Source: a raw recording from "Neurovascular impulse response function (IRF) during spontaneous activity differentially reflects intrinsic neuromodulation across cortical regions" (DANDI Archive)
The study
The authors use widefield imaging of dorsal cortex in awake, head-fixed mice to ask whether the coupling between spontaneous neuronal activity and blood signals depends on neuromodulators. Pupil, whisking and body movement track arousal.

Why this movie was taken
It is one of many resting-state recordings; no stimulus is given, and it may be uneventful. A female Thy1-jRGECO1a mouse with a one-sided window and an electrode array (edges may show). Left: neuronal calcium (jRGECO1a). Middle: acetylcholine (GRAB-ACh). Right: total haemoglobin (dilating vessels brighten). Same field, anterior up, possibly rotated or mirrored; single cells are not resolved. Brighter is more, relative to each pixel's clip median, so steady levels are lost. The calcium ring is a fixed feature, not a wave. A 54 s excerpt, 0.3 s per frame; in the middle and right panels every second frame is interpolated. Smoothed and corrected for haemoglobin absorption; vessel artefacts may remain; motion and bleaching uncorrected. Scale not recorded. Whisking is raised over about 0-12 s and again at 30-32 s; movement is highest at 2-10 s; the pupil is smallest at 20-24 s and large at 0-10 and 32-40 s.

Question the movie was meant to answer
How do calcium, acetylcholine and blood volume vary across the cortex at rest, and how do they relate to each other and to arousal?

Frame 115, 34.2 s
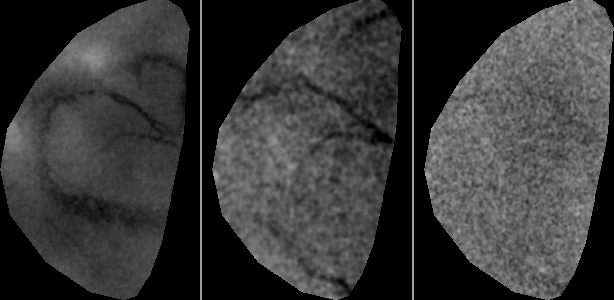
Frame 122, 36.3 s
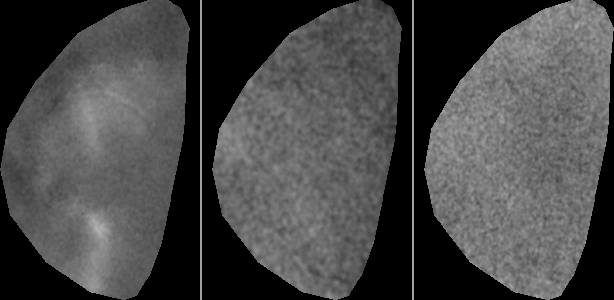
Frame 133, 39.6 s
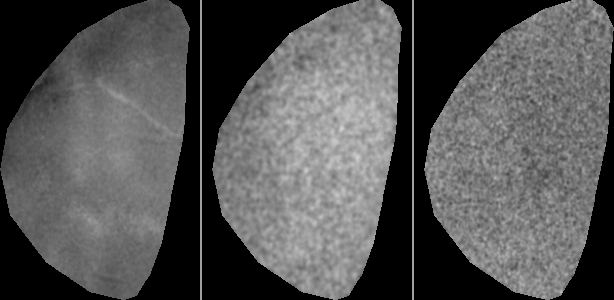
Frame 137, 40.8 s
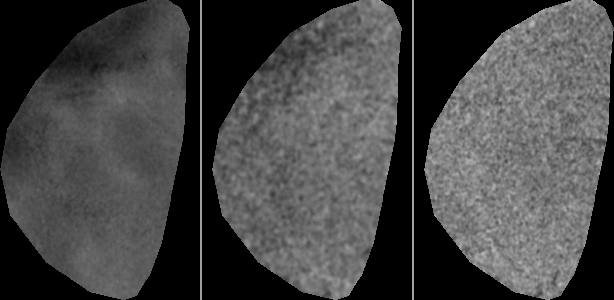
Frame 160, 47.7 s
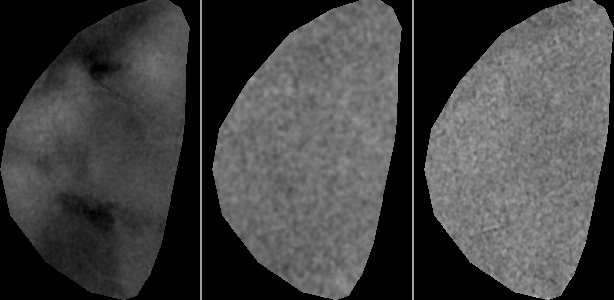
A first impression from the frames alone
The same paired calcium bout has a blood-volume response early in the clip but little or none at 39.9 s. Seen: the pair that fires at 4.2 and 6.0-6.9 s fires again in the same place at 39.9 s as part of a bout covering about half of the window. Early bouts were followed by raised medial haemoglobin; after 39.9 s haemoglobin has no excess over the pair at 40.8 s and is below its median by 42.0 s. Inference: a near-matched neuronal pattern gives a different vascular outcome, which bears directly on whether coupling depends on state. Early movement was sustained and bouts repeated, so summation is an alternative; so is a falling global vascular drive hiding a small local response. Acetylcholine was high in both periods, so it alone does not obviously explain the difference.

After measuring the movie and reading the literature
Brief burst, not weaker coupling, explains missing response
A brief burst of cortical activity at 39.9 s looks like part of a long early bout but delivers about 18 to 25 times less total activity, so its small blood-volume change, partly masked by a whole-window dip, does not show that blood-vessel coupling had changed.

What cannot be tested comes first: this is one event, no calcium-matched repeat of the same pair in another state was available, and noradrenaline was not recorded. The claim kept is narrow: this event is not evidence for altered coupling.

A pair of cortical patches active during early movement fires again at 39.9 s, this time with no rise in raw blood volume. The pair is real: its maxima return to within a few pixels and the map correlates 0.89 with the early one.

The two bouts are not matched in what vessels integrate. The early bout lasts about nine seconds and its calcium clips the display; the late one is above half-peak for a single 0.3 s frame medially. Integrated calcium differs at least 18-fold medially and 25-fold laterally. That meets the reader's own refutation condition.

A response of only 0.1-0.16 uM was expected, against ordinary haemoglobin changes of 0.2 uM SD, while haemoglobin fell across the whole window. After global removal the medial patch rises 0.11-0.14 uM; against lateral and anterior cortex 0.147 is observed and 0.157 predicted from the early bout. All five regions fall nominally below prediction, by at most 0.54 SD. Subtracting a global signal can create such a rise, the rise depends on reference, its map is no better than chance, and power is 35-53%. I claim compatibility with a linear response, not proof.

With each event held out of the fit, the 39.9 s event has residual z -0.35 locally and -1.74 raw. Of 48 brief wide events in six clips, 5 exceed 2 SD on either measure, and half lie below prediction. Pupil size does not predict the local residual (rho 0.00) and only weakly the raw one (-0.24, p 0.10). Brief events without raw rise are ordinary: 18 of 48, in all six clips, though such events raise haemoglobin on average.

Against my reading stand the raw fall, window-dependent gain, an early haemoglobin rise that began after little calcium (mostly window-wide), and a same-mouse sustained bout with a smaller local rise than this clip's. What caused the global dip is untested. Acetylcholine was not equally high: 2.6 early, 0.94 late.

State-dependent coupling is the dataset's own theme, but this event does not test it. The nearest opened work, PMC4922613, already describes local responses beneath global pupil-linked fluctuations; PMC7758068 shows grading with bout duration, PMC9235295 linear filtering. Nothing is left as new. The source paper was not found.

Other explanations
1. True state-dependent loss of the local response at 39.9 s. For: dandiset abstract says IRF prediction fails at high arousal; pupil is large at 32-40 s; all five local ROIs nominally fall below prediction. Against: none beyond 0.54 SD; held-out z -0.35; no pupil relation locally in 48 events; the same mouse's event at 23.1 s in 16137767, also at a relatively large pupil, responded MORE than predicted (local z 2.33). About 7%.
2. Extra movement-linked dilation early, beyond calcium. For: movement peaks then and the onset rise is largely window-wide. Against: early medial HbT map matches the calcium map (r 0.86). About 8% as the main cause; may well contribute.
3. Acetylcholine gating. GRAB-ACh was 2.6 early and 0.94 late in the medial ROI, so not equally high; inseparable from calcium here. About 1%.
4. Processing artefact. Early calcium clips at display white, so the dose ratio is a lower bound. Clip-median subtraction removes offsets, not pre/post changes. Drift could add to the slow early medial excess. Interpolated HbT frames were excluded. Global subtraction can itself create a local rise, and could have produced the +0.11-0.14. About 1% for the dose difference itself.

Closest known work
Nearest: PMC4922613 (opened, passages): awake-mouse visual-cortex haemodynamics are a local component plus a large global one correlating with pupil. Same: local response under global swings. Differs: visual stimuli, no calcium or acetylcholine. Left as new: nothing in principle, only one more example.
PMC7758068 (opened, passages): HbT grades with whisking duration (2.5 uM brief, 7.1 moderate, larger for extended). Same: duration sets response size. Differs: electrophysiology, whisking-defined averages.
PMC9235295 (opened, passages): spontaneous blood signal approximates firing rate filtered by an HRF about 3 s wide, held-out median r 0.49; residuals shared across the slice. Differs: functional ultrasound and Neuropixels.
PMC11177117 (opened, passages): apparently related imaging system.
PMC10592480 (not opened; abstract openings only): pan-cortical neural and haemodynamic imaging.

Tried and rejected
Channel misalignment: masks coincide exactly after offset. Noise-only pair: rejected. Kernels fitted to late data only: unstable gains, taus near the search limit. Spatial template of the HbT change: no better than chance. Block-wise averages superseded by area-defined events. In the a check printout, the line 'local obs below pred 8' is a mislabelled count of negative predictions and is not used; the correct count is 24 of 48. Same-mouse sustained bout: 34 %s gave only about 0.1-0.3 uM local rise, less than the main clip's, suggesting gain may vary between recordings; not pursued. Limits: 8-bit display data, clipped early calcium, HbT every 0.6 s, one target event, references containing active cortex, events within a movie not independent.

